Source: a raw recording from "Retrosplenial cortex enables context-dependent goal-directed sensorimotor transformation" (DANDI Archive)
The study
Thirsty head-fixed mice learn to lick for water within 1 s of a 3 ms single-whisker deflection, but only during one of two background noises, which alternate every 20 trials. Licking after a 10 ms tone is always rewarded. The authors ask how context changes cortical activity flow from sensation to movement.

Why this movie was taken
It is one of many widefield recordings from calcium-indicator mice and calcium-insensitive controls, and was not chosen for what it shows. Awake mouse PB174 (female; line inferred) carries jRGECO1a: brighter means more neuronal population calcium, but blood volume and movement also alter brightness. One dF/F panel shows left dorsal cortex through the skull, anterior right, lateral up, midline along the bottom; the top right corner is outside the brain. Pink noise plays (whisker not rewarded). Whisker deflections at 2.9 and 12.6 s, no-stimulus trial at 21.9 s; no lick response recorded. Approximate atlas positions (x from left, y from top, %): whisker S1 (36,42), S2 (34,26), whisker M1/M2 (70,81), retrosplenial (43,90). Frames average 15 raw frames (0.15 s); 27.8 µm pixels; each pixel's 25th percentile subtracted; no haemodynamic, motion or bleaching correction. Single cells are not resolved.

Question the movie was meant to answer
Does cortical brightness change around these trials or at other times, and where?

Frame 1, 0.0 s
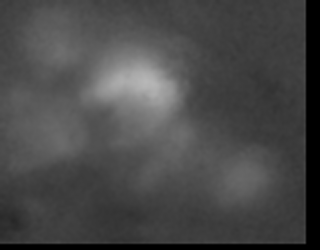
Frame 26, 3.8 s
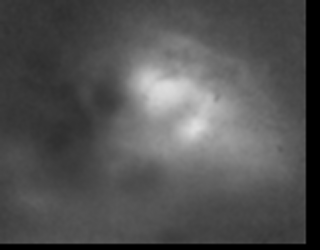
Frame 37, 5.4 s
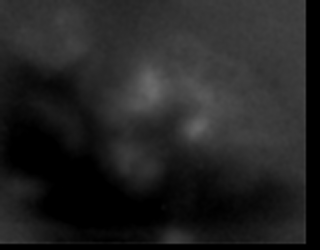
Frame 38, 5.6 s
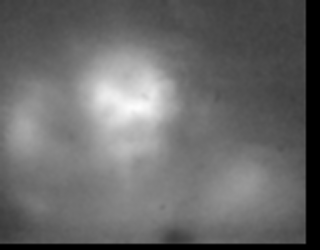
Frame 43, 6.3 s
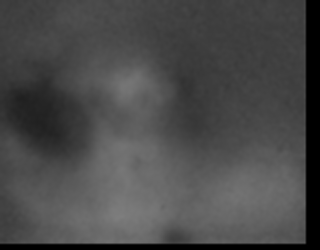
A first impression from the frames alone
The frontal partner focus seems to shift with the active somatosensory site, like a topographic S1-M1 map. Seen, with positions judged by eye: when the somatosensory peak is far anterior (17.0 s) the frontal partner is most lateral. With face peaks (0.0, 3.3, 10.1, 23.1, 24.6 s) it is intermediate. With bursts centred on whisker S1 or including medial S1 (21.3, 11.3 s) it is more medial and elongated, nearer the atlas whisker M1/M2 position. Known: S1 and M1 are reciprocally and topographically connected. Inference: spontaneous bursts may use a point-to-point map rather than one fixed face-frontal circuit. That would also explain why whisker S1 correlated only 0.19 with the fixed frontal focus in my summary: that site may be the face partner, while the whisker partner lies medial to it.

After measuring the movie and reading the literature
Touch-area bursts pair with matching frontal spots
In 30 seconds of one awake mouse's brain activity, a bright spot in frontal cortex shifted sideways in step with which part of the body-touch map was active; four other clips from three mice in all showed the same trend, two of them weakly.

What could not be tested comes first. There was no movement trace or haemodynamic correction, frames were not grouped into independent events, and only one calcium-insensitive control was opened. So the cause, the direction and the part played by direct axons are untested.

What is seen is a moving frontal partner. In the main movie, 77 of 200 frames contain both an S1 and a frontal peak; the further anterior the S1 peak, the more lateral the frontal one (rho -0.77, 0 of 171 time shifts reach it, strongest at zero lag). Moving a seed from whisker S1 to anterior face moves the frontal peak from medial to lateral even without filtering, in both halves and outside trial windows. Whisker S1 matches its own medial site at 0.62 and the face partner at 0.26, which answers the first reader's puzzle. Their individual frames are less tidy: 11.3 s yields no accepted S1 peak and 26.9 s departs from the rule. The tongue-jaw end was not measured.

The sign repeats in 4 of 4 other calcium movies, clearly in 2 (one from PB174, one from PB177) and weakly in 2 (p 0.041 and 0.018, not specific to zero lag). Without filtering, only PB177 repeats the order.

Much speaks against a stronger claim. Seed-line slopes stay inside their shift nulls in all five movies. The tdTomato control passes the matched-pair contrast, needs several modes and gives similarly ordered partial maps, so broad blood or motion gradients mimic part of the pattern. It lacks a frame-wise link (p 0.14) and a clear separate focus, but two calcium movies have a focus only slightly clearer. A simulated fixed focus fails, one run each; two mixed foci come close to the data.

The best explanation is body-part-matched co-activation of S1 and frontal cortex, about 75% likely. A continuous point-to-point map is not separated from two or three neighbouring motor areas mixed in varying ratio, because widefield blur makes mixing look smooth. Averaging to 0.15 s hides any lead or lag, and movement could drive both ends.

This is expected biology. The nearest paper opened is the source itself, which computed seed maps from whisker and tongue-jaw sites in quiet windows. Other widefield work links spontaneous barrel and motor signals to axonal networks (PMC5328594) and matches barrel and motor seeds (PMC5438099); M1 is said to mirror sensory somatotopy (PMC5798595). Vanni & Murphy 2014 could not be read. What may be new is only the frame-by-frame tracking. The next test is the same regression over whole sessions, event by event, with whisker and jaw movement removed and several controls.

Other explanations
The forms below overlap, so their probabilities do not sum to one.

1. Fixed focus plus proximity gradient or medial background: about 15% as the main cause. For: several control statistics resemble the calcium ones. Against: main-movie frame-wise link and separate focus; simulations, one run each with chosen parameters, fail. The control's focus is 0.01-0.06 above the saddle (4 of 5 seeds; none found for the fifth). The calcium margin is wide in main and other2 (0.32-0.55) but narrow in other5 and other3 (down to 0.07, and no focus for one other5 seed).

2. Two or three discrete frontal areas mixed in varying ratio, still body-part matched: about 45%. A two-focus simulation gives a similar, rougher progression, and widefield blur can make mixing look continuous. Not separated by my tests.

3. Movement driving matching S1 and motor sites together: about 40% likely to contribute. Untested.

4. Blood, vessels or brain motion as the main cause: about 8%. Sub-second and focal in the main movie, but only one control, from another mouse with a strong edge artefact, and no haemodynamic correction.

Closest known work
Nearest opened: PMC13313688. Same dataset, same idea of seed maps of baseline activity from several S1 and frontal sites. Differs: fixed 1 mm seeds; no tracking of the frontal peak described in passages read.
PMC5328594 (opened): widefield GCaMP seed maps for all locations; consensus networks reflect major axonal projections, barrel cortex with motor cortex. Differs: aimed at single-neuron spike maps; no frontal-peak regression in passages read.
PMC5438099 (opened): barrel and M1 seeds placed to maximise their remote correlation. A software paper; no topographic analysis in passages read.
PMC3556600 (opened): rat tracing; S1 whisker terminals lie at the AGm-AGl border and shift from medial to lateral rostrally. Anatomy of whisker regions only.
PMC5798595 (opened): introduction says M1 movement sites appear to mirror sensory somatotopy. Stimulation study.
Not readable: Vanni & Murphy 2014 (PMC6608481), probably the true nearest by its title; ids recalled for Mohajerani 2013, Lim 2012 and Zingg 2014. Leads only.
Left as possibly new: frame-by-frame tracking of the frontal peak by the S1 peak, in one strong movie and two clear repeats.

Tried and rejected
- Seed-line slope as a test: negative in 5 of 5 calcium movies for all filters tried (-0.70 to -0.98), but inside each shift null and -0.02 to -0.46 in the control. Not used as proof.
- Matched-pair contrast as a specific test: the control passes too. PB177's whisker seed slightly prefers the middle site (0.48 against 0.45).
- Reduced rank as proof of a map: the control needs rank 3 (0.24 to 0.54), and two calcium movies gain almost nothing.
- S1 x versus frontal x: 0.34 in main, 0.02-0.27 in other calcium movies.
- Tongue-jaw S1 and limb seeds: frontal maximum at the window edge, so the tongue-jaw end of the proposed map is not measured.
- Reverse seeding: ordered, but some S1 peaks lie at the window edge and the control is nearly ordered.
- Could processing have made it? The per-pixel percentile subtraction is a constant and cannot change correlations. Averaging 15 frames hides lags under 0.15 s, so zero lag says nothing about direction. Smoothing and scatter favour apparent continuity. Global-signal removal and my band-pass can create negative or focal correlations; the main movie and PB177 keep the order without them, the other three do not. The 30 s excerpt limits events.

